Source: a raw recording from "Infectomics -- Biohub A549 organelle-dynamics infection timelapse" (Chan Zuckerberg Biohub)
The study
Live A549 human lung adenocarcinoma cells carrying fluorescent reporters are filmed in 3D over time on Mantis, a combined label-free and light-sheet microscope, to follow organelles with and without flavivirus infection. With this marker there are 9 uninfected fields (well A2) and 45 dengue fields (MOI 5, five other wells).

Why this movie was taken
It is one of the uninfected control fields, with no virus or vehicle added; it was not chosen for what it shows. Left: fluorescence, green = TOMM20 (mitochondria), magenta = pAL40 (viral infection reporter). From general knowledge, not the record, such sensors are anchored in the endoplasmic reticulum and move into the nucleus when cut by the viral protease. Right: label-free phase of the same field, one plane. 67 frames, 30 min apart, about 4 to 37 h after the other wells were infected; 0.227 µm per pixel. Fluorescence is a projection that may not span the full cell depth, shown at fixed contrast with gamma 0.7; bright parts can saturate. Bleaching, drift and focus are uncorrected. Fields of one well may overlap.

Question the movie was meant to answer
Without virus, how do the cells, their mitochondria and the reporter's brightness and location behave over this period, as a baseline for the dengue wells?

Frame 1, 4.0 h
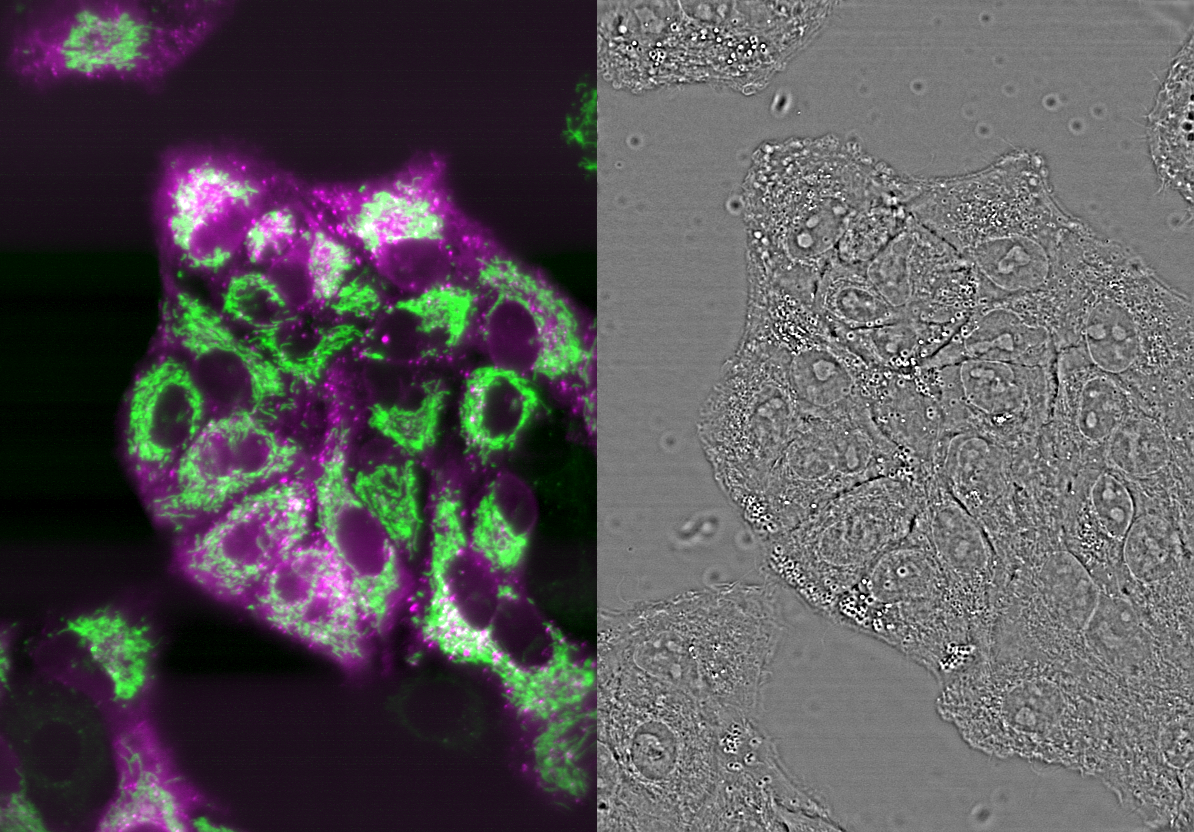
These A549 cells, a lung adenocarcinoma line of alveolar epithelial origin, grow as a cohesive island with free edges, and phase shows closely apposed borders and interphase nuclei with prominent nucleoli. TOMM20 is a receptor of the import complex in the mitochondrial outer membrane, so it outlines the whole organelle, whose shape reflects the balance of fusion, fission and transport along microtubules. The pAL40 sensor is probably held on the endoplasmic reticulum until a viral protease frees it to enter the nucleus. With no virus here, the field tests how far mitochondria and sensor change through growth, crowding, division or imaging alone.

At 4 h the cells look healthy: mitochondria form dense thread-like networks that ring the nucleus or gather on one side of it, with no widespread fragmentation. Reporter level differs greatly between neighbours, probably from uneven expression, and TOMM20 is also faint in a few cells. Most nuclei are darker than the reporter-rich cytoplasm around them, as expected for uncut sensor, but several carry a diffuse haze, which could be basal leakage or cytoplasm projected above and below. Reporter puncta may be lysosomes or aggregates. Refractile granules cluster at some cell margins and junctions, possibly lipid droplets or other vesicles.

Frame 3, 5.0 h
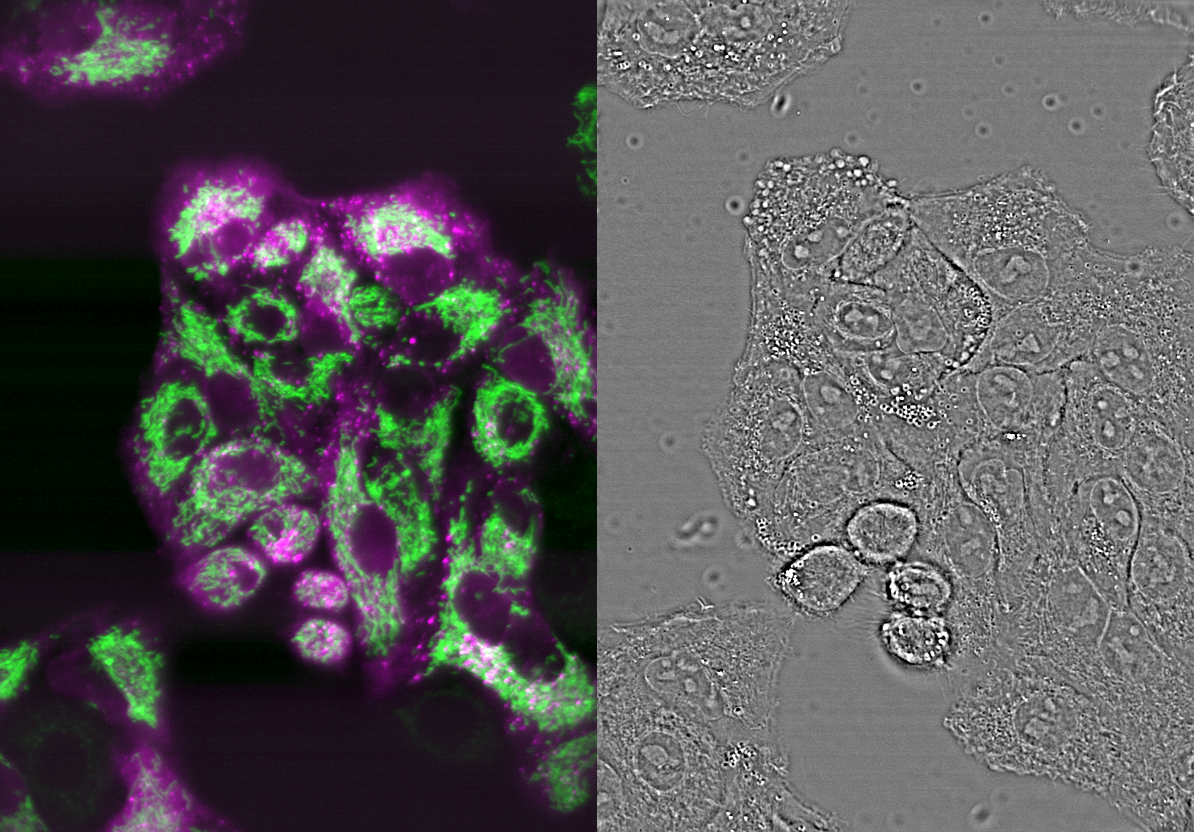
Two adjacent reporter-rich cells at the lower free edge of the island have divided, giving four rounded daughters. They were flat at 4 h. At 4.5 h one was a tight sphere while the other was still retracting, and by 5 h two compact pairs lie in the space they left. The near-synchrony suggests they were sisters from an earlier division. Four similar, intact cells argue against death as the cause of rounding.

In the sphere, TOMM20 appears as short pieces scattered throughout rather than a perinuclear network. In other cells CDK1 activates the fission factor Drp1 in mitosis, helping both daughters inherit mitochondria, though rounding also compresses the projection. The reporter lost its nuclear shadow there, as expected once the envelope breaks down. The earlier pair already shows threads and darker nuclear areas, so nuclei and networks are probably re-forming. For the dengue wells, this is a virus-free source of transient rounding, fragmented-looking mitochondria and apparent nuclear reporter; non-dividing neighbours keep their networks.

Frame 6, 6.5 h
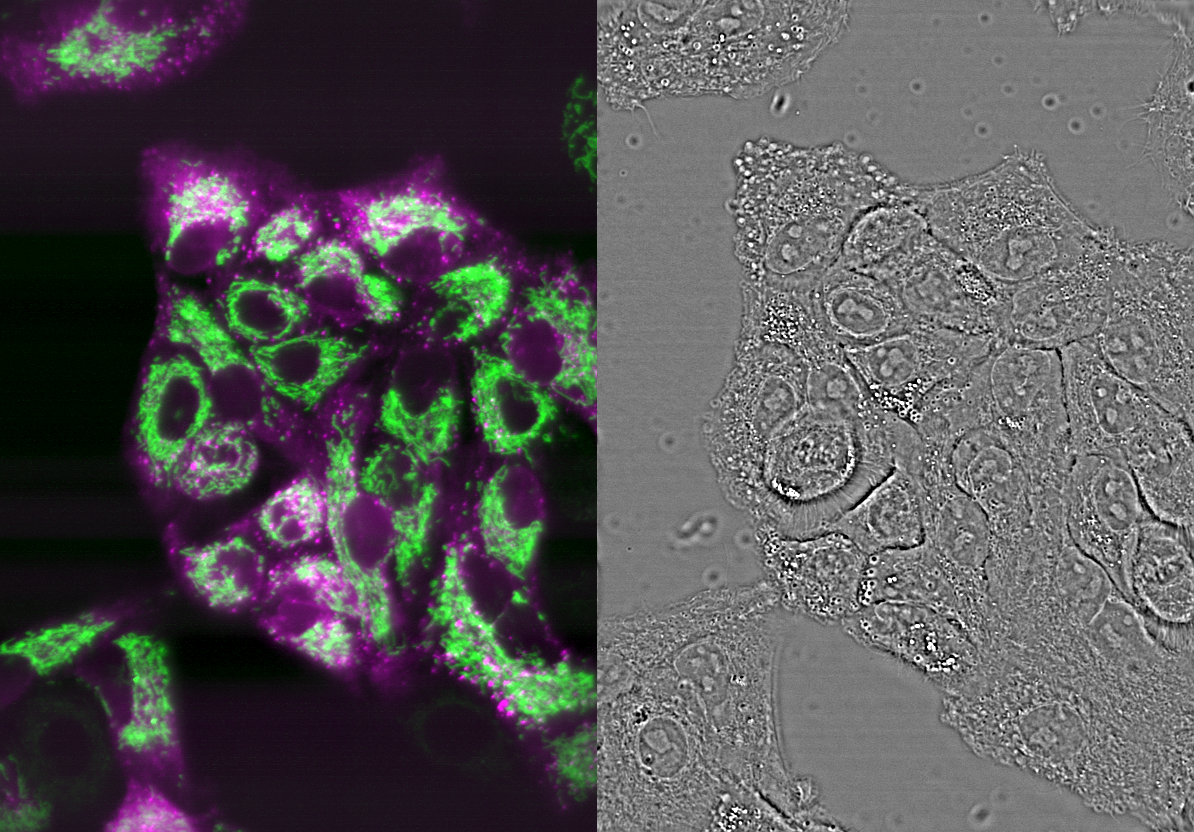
The four daughters have completed mitotic exit and rejoined the island. They flattened mostly within the first half hour, then widened along the free edge as adhesions and actin protrusions probably re-formed. TOMM20 again outlines threads around or beside their nuclei, so the scattered appearance was transient. Reporter puncta still cluster in these cells, and a diffuse haze covers a nucleus in the later pair; retained sensor or overlying cytoplasm could explain it without viral cleavage.

Just inside them, a broad reporter-positive cell is now probably entering mitosis. It was still flat at 6 h, but by 6.5 h its body has contracted into a thick-rimmed disc trailing retraction fibres, with granular contents and no clear nucleoli. This fits cortical tension and adhesion loss, though chromosomes are not resolved. Its mitochondria are drawn inward yet still look threadlike, suggesting that rounding can precede obvious fragmentation. A second cell, deeper in the island and poor in TOMM20, has also rounded, supporting continued proliferation in this control.

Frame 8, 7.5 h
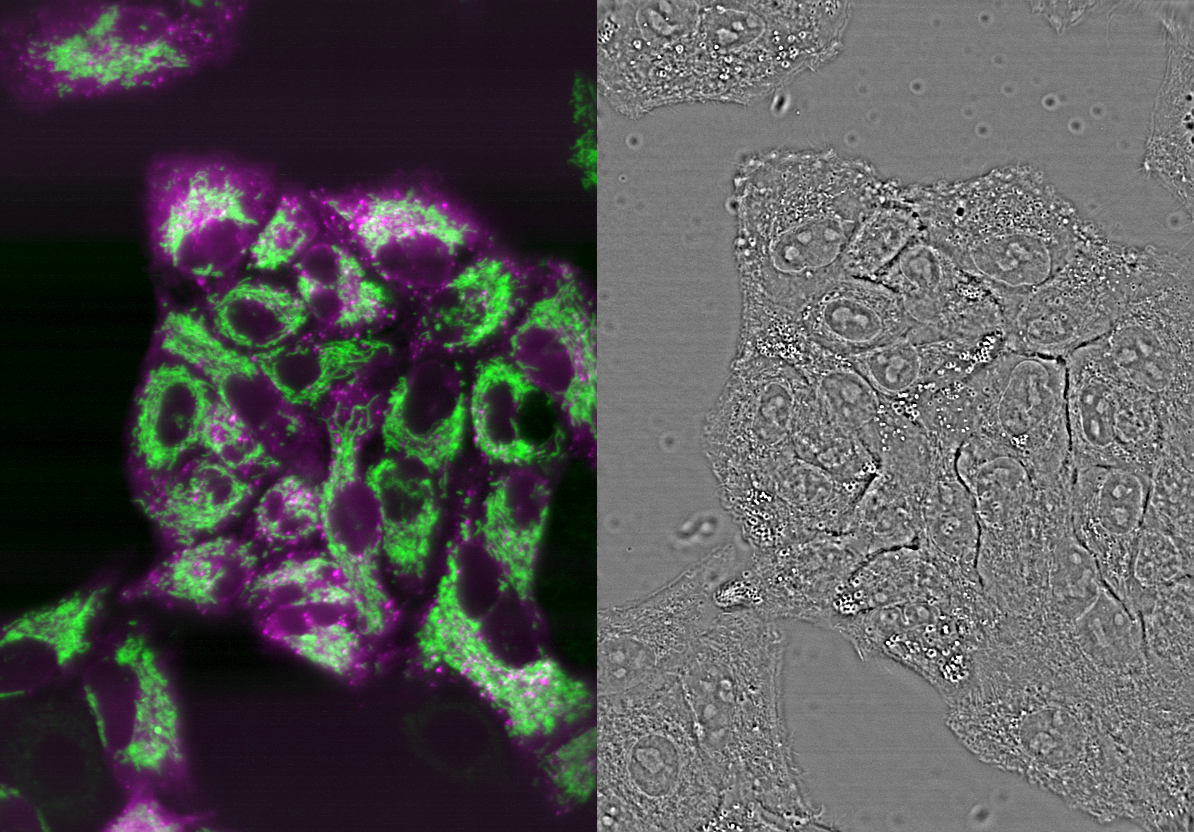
The broad cell just inside the free edge has completed division, confirming that its rounding was mitotic. By 7 h two compact daughters face each other across a fresh cleft. By 7.5 h both have flattened, nuclear outlines are visible in phase, and the cells have reclaimed the gap left by retraction, so rounding, cleavage and respreading took roughly 1 to 1.5 h.

TOMM20 stayed partly threadlike at every sampled point and now surrounds dim nuclear areas. This supports fragmentation being partial or brief here; the 30 min sampling could miss it. The inner daughter has less TOMM20 and more conspicuous reporter puncta, perhaps from uneven partitioning or its orientation in the projection. The TOMM20-poor round cell has also flattened and probably divided, though its daughters are hard to identify.

A free-edge daughter extends a granular, reporter-positive protrusion toward the neighbouring island, consistent with renewed motility. Non-dividing cells keep their networks, with no widespread nuclear gain of reporter.

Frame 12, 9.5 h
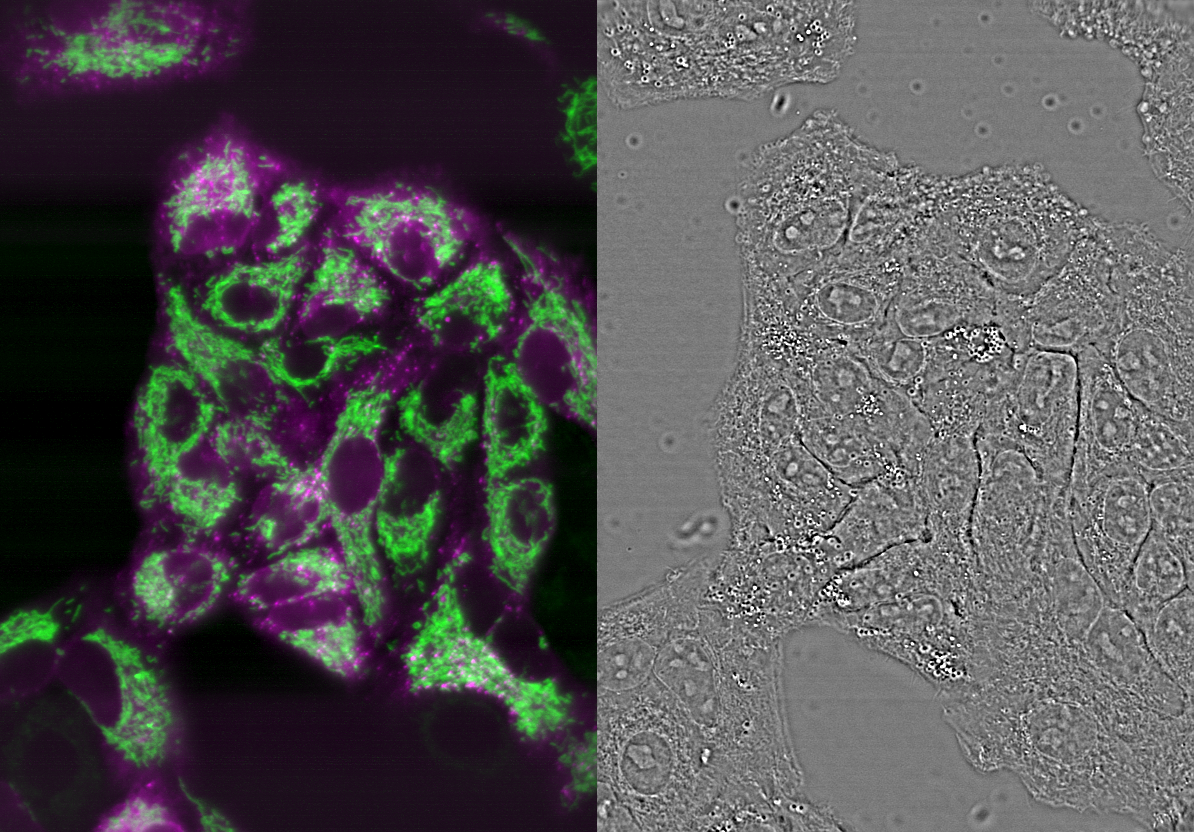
No cell rounds up at the sampled times, so this interval shows spreading and shape change after the divisions. The flattened cells stay spread, and the daughter that reached toward the neighbouring island now meets it through a broad, granule-rich contact. Its mitochondria lie mostly on the side facing that island, perhaps because organelles and the microtubules carrying them have repolarised. Another free-edge cell, at the far end of the island, pushes out a pointed protrusion by 9 h and keeps it at 9.5 h. Short mitochondrial threads lie toward its base, fitting active migration rather than retraction.

Networks are rearranged between frames yet remain threadlike. At the upper margin, one cell's mitochondria change from a cap beside the nucleus to an arc around it, so perinuclear redistribution alone would not indicate infection.

Diffuse reporter persists over several nuclei, clearest in the elongated central cell, where it rivals the surrounding signal. Uncleaved sensor beyond the nucleus or basal leakage could explain this, so the dengue wells need a rise within individual cells.

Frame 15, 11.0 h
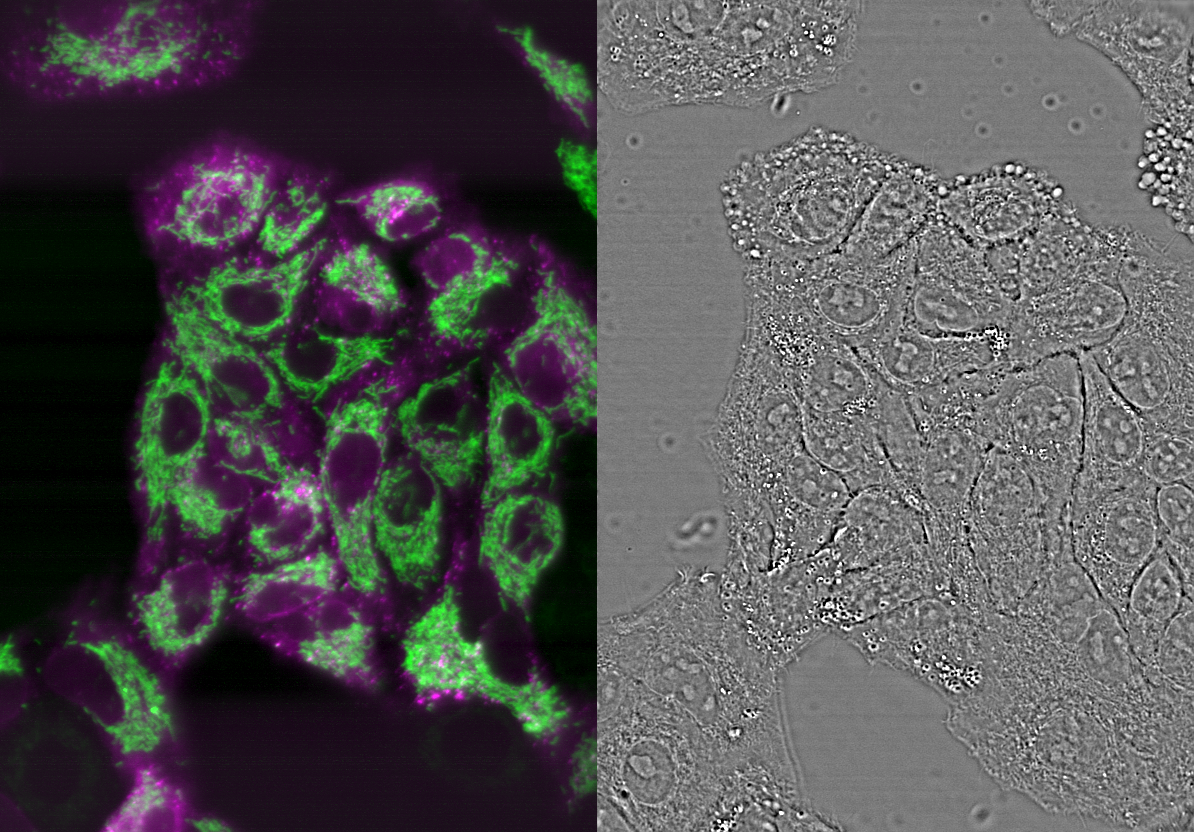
A cell at the upper free edge, probably the one whose mitochondria had formed an arc by 9.5 h, has passed through mitosis. It was still spread at 10 h, was a sphere trailing retraction fibres at 10.5 h, and by 11 h is lower, with a re-formed nuclear outline. A second nucleus just inward, with few mitochondria around it and diffuse reporter, probably belongs to its sister, so division and early respreading fit within about an hour.

In the sphere, TOMM20 stayed threadlike around a dark centre, where condensed chromosomes probably exclude organelles, again without complete fragmentation. The reporter gathered into coarse puncta that partly persist in the edge daughter.

That daughter now has a beaded margin, probably blebs, which in other cells accompany mitotic exit. The corner neighbour is beaded too; its mitochondria have moved from a cap to surround the nucleus, perhaps as it retracts. Across the gap, a partly visible cell has larger blebs with strong, compact TOMM20; mitotic exit or early death could explain it. Elsewhere, networks persist.

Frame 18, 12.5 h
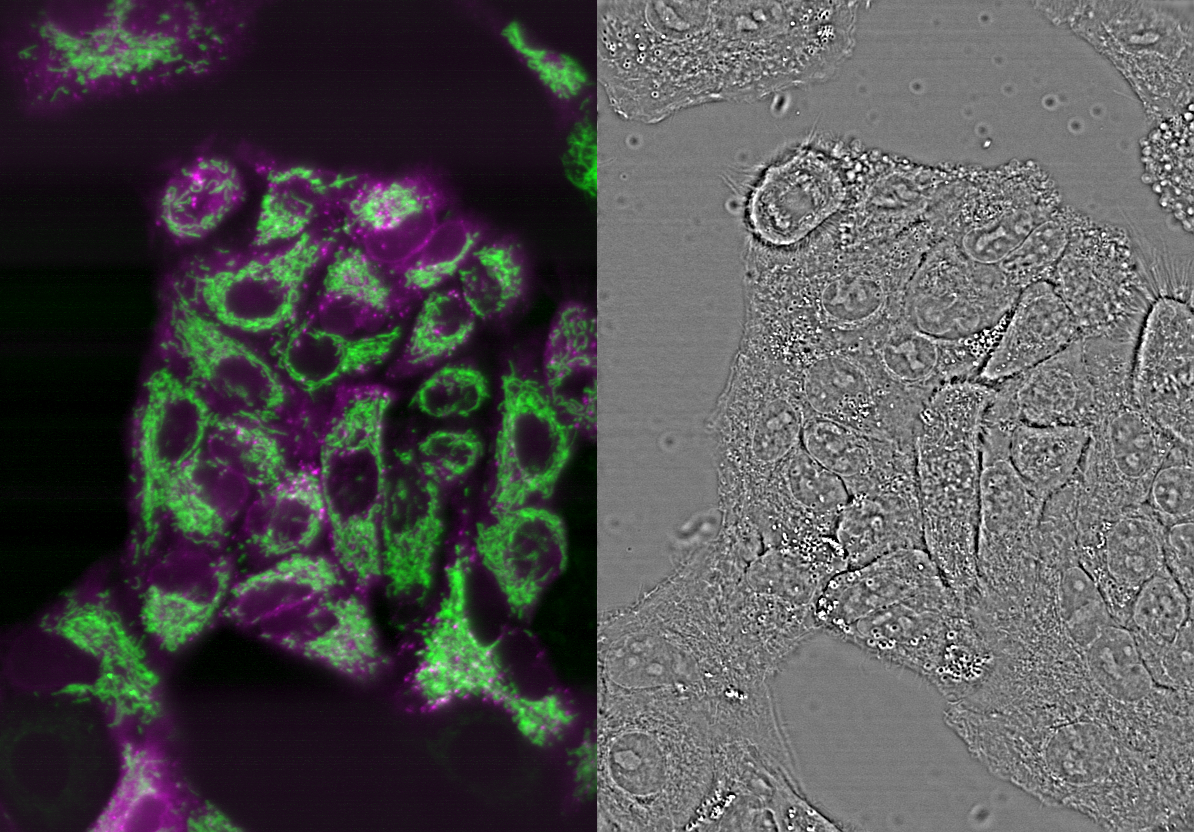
The island is going through a burst of mitosis. A cell in its upper part rounded at 11.5 h, split into two daughters by 12 h and is respreading. Its neighbour was flat at 11.5 h, a sphere at 12 h and two cells by 12.5 h. In that sphere, threadlike mitochondria parted around a dark band, probably the metaphase plate; the daughters lie on either side of it, each with a TOMM20 ring around its nuclear area. Mitochondria therefore stay threadlike while being shared out.

The blebbed corner cell has now rounded up, with retraction fibres and a central bar that is probably aligned chromosomes, so its earlier change was likely a prelude to division. A reporter-rich cell on the opposite side is also rounding, and the elongated central cell has contracted, perhaps entering mitosis. Its nuclear haze has faded, arguing against progressive sensor release there.

The cell across the gap is still compact and blebbed after 1.5 h, making ordinary mitotic exit less likely, though death is unproven.

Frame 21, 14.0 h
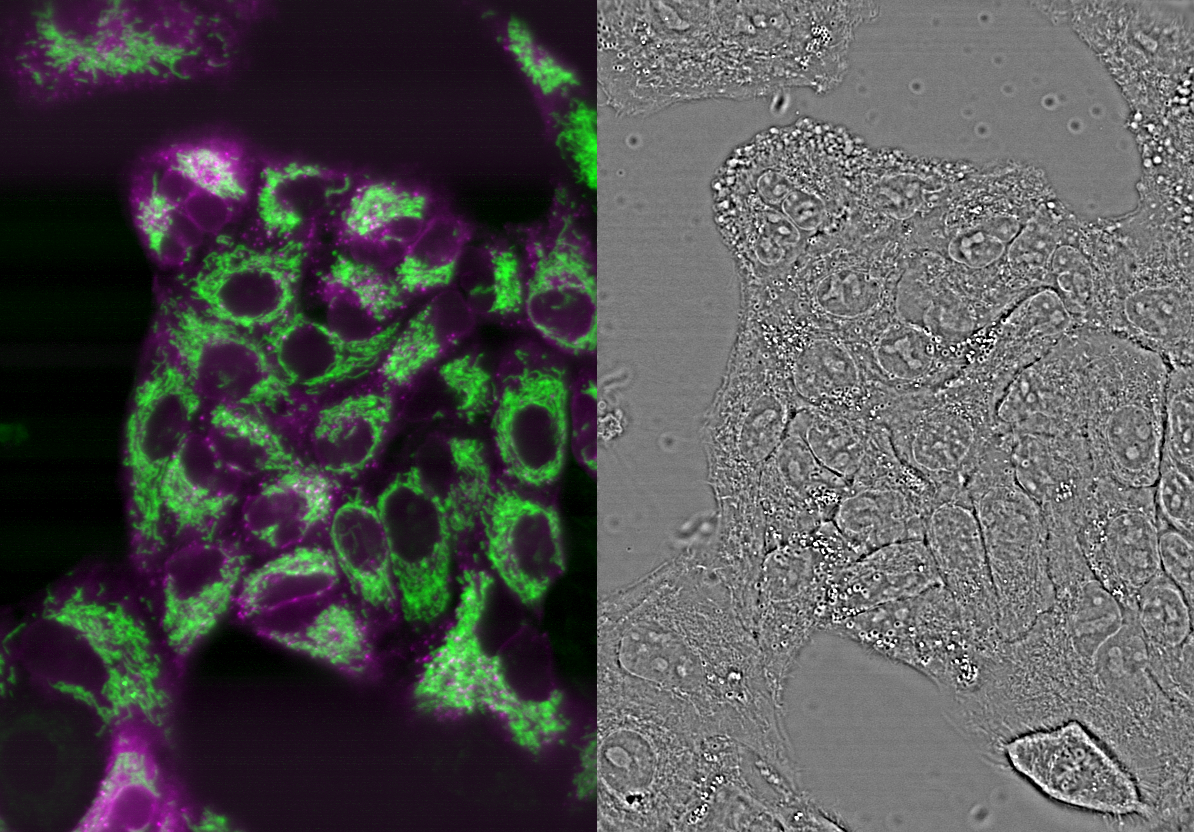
The mitotic burst is resolving into respread daughters, and one division leaves an unusual nucleus. The corner cell, confirmed as mitotic, is two cells by 13 h. One daughter's nucleus re-forms as a single oval, pinches to a dumbbell by 13.5 h and by 14 h shows two rounded compartments, each with nucleoli and a reporter rim, under one mitochondrial cap. No further cleavage accompanies this, so a lobed or partitioned nucleus is likelier than two cells; a chromosome-segregation error is one possible cause. Its sister's nucleus is also lobed, and their shared edge stays beaded.

The elongated central cell is a compact pair packed with TOMM20 threads at 13 h, and by 13.5 h two flattened daughters are rebuilding perinuclear networks. The reporter-rich cell on the opposite side has flattened, probably with a sister beside it.

The daughters born by 12.5 h shifted mitochondria from rings to one-sided caps within 1 to 1.5 h, perhaps as microtubules reorganised. The blebbed cell across the gap has spread by 14 h with fewer blebs, so early death looks unlikely. A large cell on the lower free edge, flat at 13.5 h, has abruptly contracted, probably entering mitosis. No sustained nuclear reporter gain appears.

